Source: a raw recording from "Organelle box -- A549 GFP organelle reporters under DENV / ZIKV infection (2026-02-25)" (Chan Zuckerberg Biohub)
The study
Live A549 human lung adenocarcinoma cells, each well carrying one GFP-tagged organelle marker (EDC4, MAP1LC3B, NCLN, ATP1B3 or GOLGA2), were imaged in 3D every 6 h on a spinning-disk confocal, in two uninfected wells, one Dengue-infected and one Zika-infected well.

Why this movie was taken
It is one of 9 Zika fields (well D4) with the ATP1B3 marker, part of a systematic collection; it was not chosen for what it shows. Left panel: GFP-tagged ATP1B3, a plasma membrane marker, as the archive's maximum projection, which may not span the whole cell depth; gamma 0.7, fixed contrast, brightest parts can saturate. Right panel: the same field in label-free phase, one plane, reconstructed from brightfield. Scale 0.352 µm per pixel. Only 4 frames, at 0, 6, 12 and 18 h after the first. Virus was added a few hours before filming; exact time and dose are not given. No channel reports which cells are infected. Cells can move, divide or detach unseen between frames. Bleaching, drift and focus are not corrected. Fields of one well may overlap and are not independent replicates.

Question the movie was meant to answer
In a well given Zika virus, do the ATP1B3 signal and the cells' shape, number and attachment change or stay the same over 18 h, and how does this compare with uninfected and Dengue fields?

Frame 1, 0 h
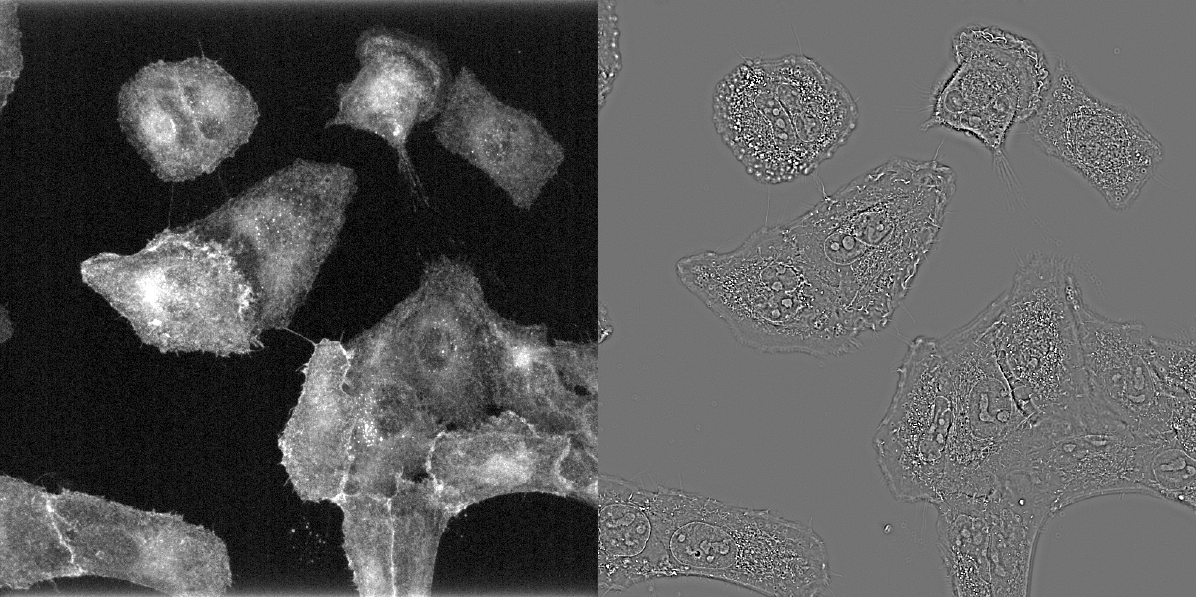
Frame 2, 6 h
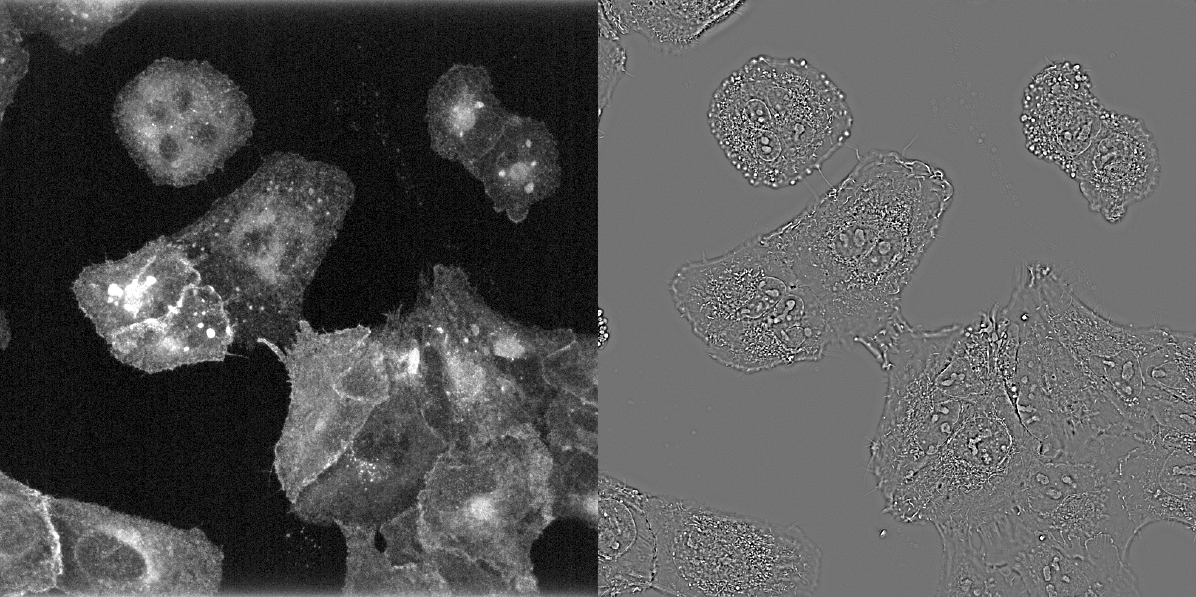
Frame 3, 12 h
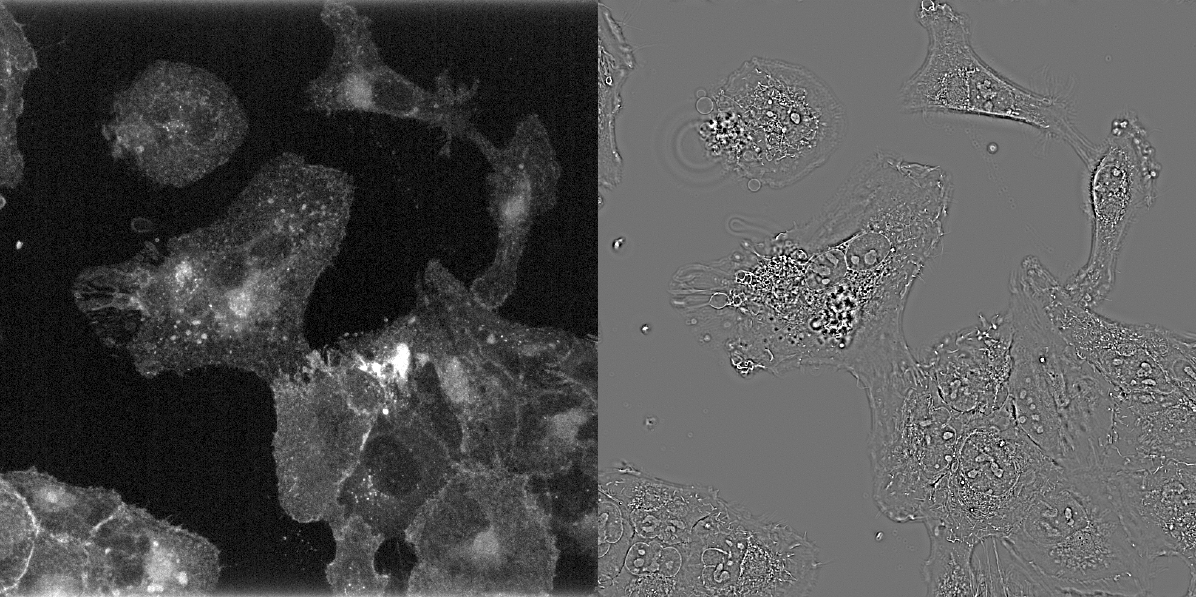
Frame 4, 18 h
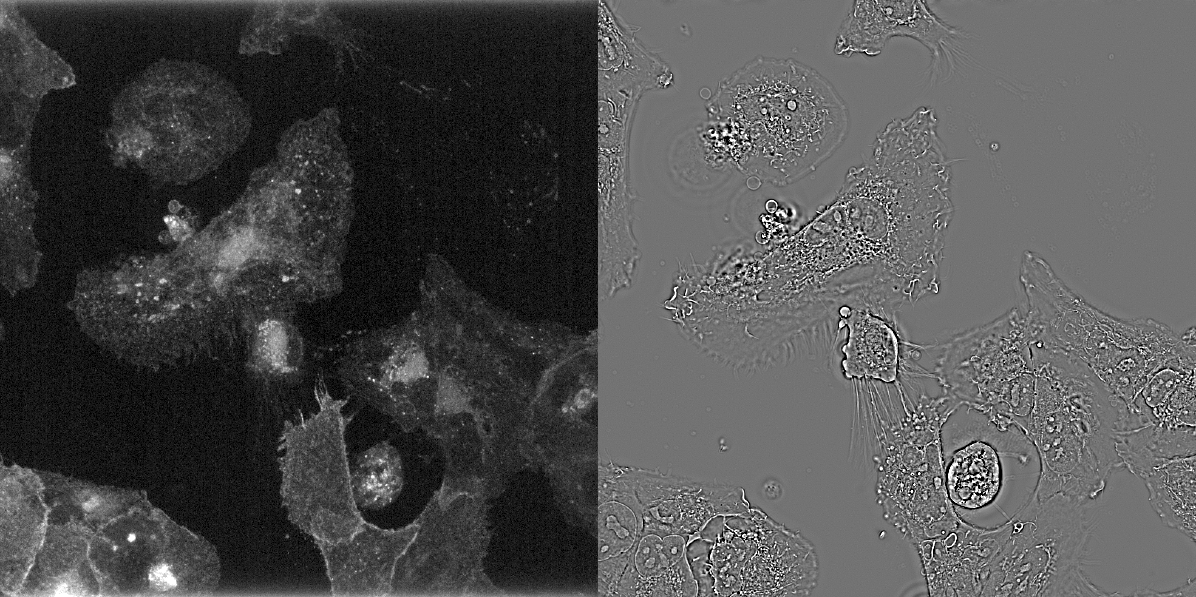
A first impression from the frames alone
ATP1B3 gathers in large rounded intracellular bodies within one 6 h interval, in several separate cells. Seen: at 0 h the internal ATP1B3 is mostly a diffuse perinuclear glow with small puncta. At 6 h several cells that do not touch each other hold large, rounded, very bright bodies, while their borders stay labelled. The earlier notes found similar bodies in another Zika field at 6 h but not in the uninfected fields or the one Dengue field. Inference: internalised pump may be held in swollen endosomes or lysosomes, or newly made β3 may be stalled in the secretory pathway. Persisting border signal fits a partial block rather than total failure of delivery. The background does not predict such bodies for a plasma membrane marker.

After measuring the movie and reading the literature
Sodium-pump subunit fills large bodies in Zika-well cells
Six hours into filming a Zika-treated well, cells in both of the two fields examined held a tagged sodium-pump subunit, normally at the cell surface, in round bodies about 2–5 µm wide (22 counted), while the same scoring found none at that time in two uninfected and two Dengue fields.

What is missing comes first. No channel shows infection, no second label names a compartment, only one Zika well exists, and the images are maximum projections. Cause and mechanism are therefore untested.

ATP1B3 is the β3 subunit of the sodium pump and should mark the cell border. In this field at 0 h it does so, with diffuse glow, small puncta and a few brighter blobs inside. At 6 h at least five cells contain large round bright bodies: both bright central cells, both cells of the upper pair and the upper main island. Borders remain labelled. Unsaturated bodies have the same form as clipped ones, so clipping does not create them.

I opened one further Zika field, two uninfected fields from separate wells and two Dengue fields. Shuffled candidates from 24 frames were scored without file names, although I had already seen the movies. At 6 h, 2 of 2 Zika fields held 22 strict bodies and 4 of 4 other fields held none; lenient scores were 24 and 2. Across all frames the strict counts were 51 and 2, both of the latter in one Dengue field at 18 h, and one Zika body was present at 0 h. Unscored automatic counts were weaker, about 1.2- to 7-fold after 0 h, and one loose detector barely separated the wells. The observation stands for these fields, but bodies persist beyond 6 h and Dengue is not strictly negative.

My leading guess, below even odds, is protein held in remodelled early secretory membrane. Many bodies surround a bright perinuclear mass, and Zika is known to build a perinuclear ER matrix and several factories per cell, some with bloated ER and without Golgi stacks. Swollen endosomes are nearly as plausible: the filled profiles do not exclude a hollow shell, which a maximum projection also fills. Projection may also merge stacked vesicles or debris lying above a cell, though it would act on control wells too. Phase texture was higher at bodies than around them in five of six frames, markedly at 18 h in the main movie, which leaves debris or dense material possible. Zika fields dim over time, which could help a relative-contrast rule, but one Dengue field dims similarly without bodies.

The record reports no result. The nearest paper opened is the tomography study of Zika factories; what remains new is a surface pump subunit in large bodies in living cells. Inhibitor work links the pump to Zika replication but, in the passages read, does not show where it goes. I treat this as a repeatable pattern within one well, probably a new example of known membrane remodelling.

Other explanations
1. Internalised pump in swollen endosomes or lysosomes: about 28%. For: discrete round bodies, some peripheral; small puncta in every well at 0 h. Against: no rim, but the projection could hide one, so this is weak.
2. Autophagosomes, ER-phagy or aggregates from ER stress: about 15%. Compatible with size and shape; untested.
3. Engulfed or overlying debris of dying cells: about 10%. For: debris and rounding at 12–18 h; higher phase texture at bodies at 18 h. Against: at 6 h the bright central cells are spread with intact borders. Phase is one plane and the projection merges heights, so it is not excluded.
4. Well effect unrelated to virus (handling, health, clonal or light stress): about 9%. Only one Zika well exists, so virus and well cannot be separated. Against: low counts at 0 h in that well and in three other wells.
Imaging: the relative-contrast rule could favour dimming cells. Foreground medians fell in ZIKV_7 (110, 91, 70, 63) and ZIKV_3 (95, 86, 75, 63), and hardly in uninfected fields; but DENV_8 fell similarly (98, 91, 78, 67) with 0 strict bodies, and the scored bodies are plain by eye. Clipping, focus or bleaching alone is very unlikely.

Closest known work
Nearest: PMC8435300 (opened by passages): Zika-infected glioblastoma cells by electron tomography; more than one viral factory per cell, type 2 with large vacuole-like bloated ER, canonical Golgi absent. Same: several large membrane bodies per infected cell. Differs: fixed cells, no surface-protein cargo, no time course. Left as new: a plasma membrane pump subunit in such-sized bodies in living cells of a Zika well; that they are the same structures is untested.
PMC7708840 (opened by passages): dense tubular matrix in central ER of Zika-infected U87 cells. Same: perinuclear circular mass. Differs: ER reporters; no plasma membrane protein in the passages read.
PMC6971992 (opened by passages): review of convoluted membranes, ER enlargement and ER-derived vacuolation; cites Monel 2017, whose text (PMC5470047) was not available.
PMC7508361 (opened by passages): vacuolation of Zika-infected myoblasts at 48 h, with a less dense ER lumen; here bodies are bright with the tag.
PMC7363852 (opened by passages): Na/K-ATPase inhibitors block Zika replication; no pump localisation in infected cells in those passages.
PMC10698153 (opened): proteome of Zika-remodelled ER; no match for ATP1B3, ATP1 or ATPase in the main text; data tables not available.

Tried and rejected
A first threshold detector mostly marked noise, membrane folds and small puncta in all movies; rejected as non-specific. A stricter shape detector gave a 1.2- to 7-fold Zika excess after 0 h but mixed in border folds and missed bodies next to bright masses; hence masked scoring of looser candidates. The phase-texture test does not identify the bodies and is partly against my earlier reading that they match ordinary cytoplasm. Filled profiles were first taken as evidence against vesicles; withdrawn, because projection can fill a shell. A last search on secretory block was refused at the limit. A sixth folder (other10) was present in /data but not one I had opened; its images were not used.

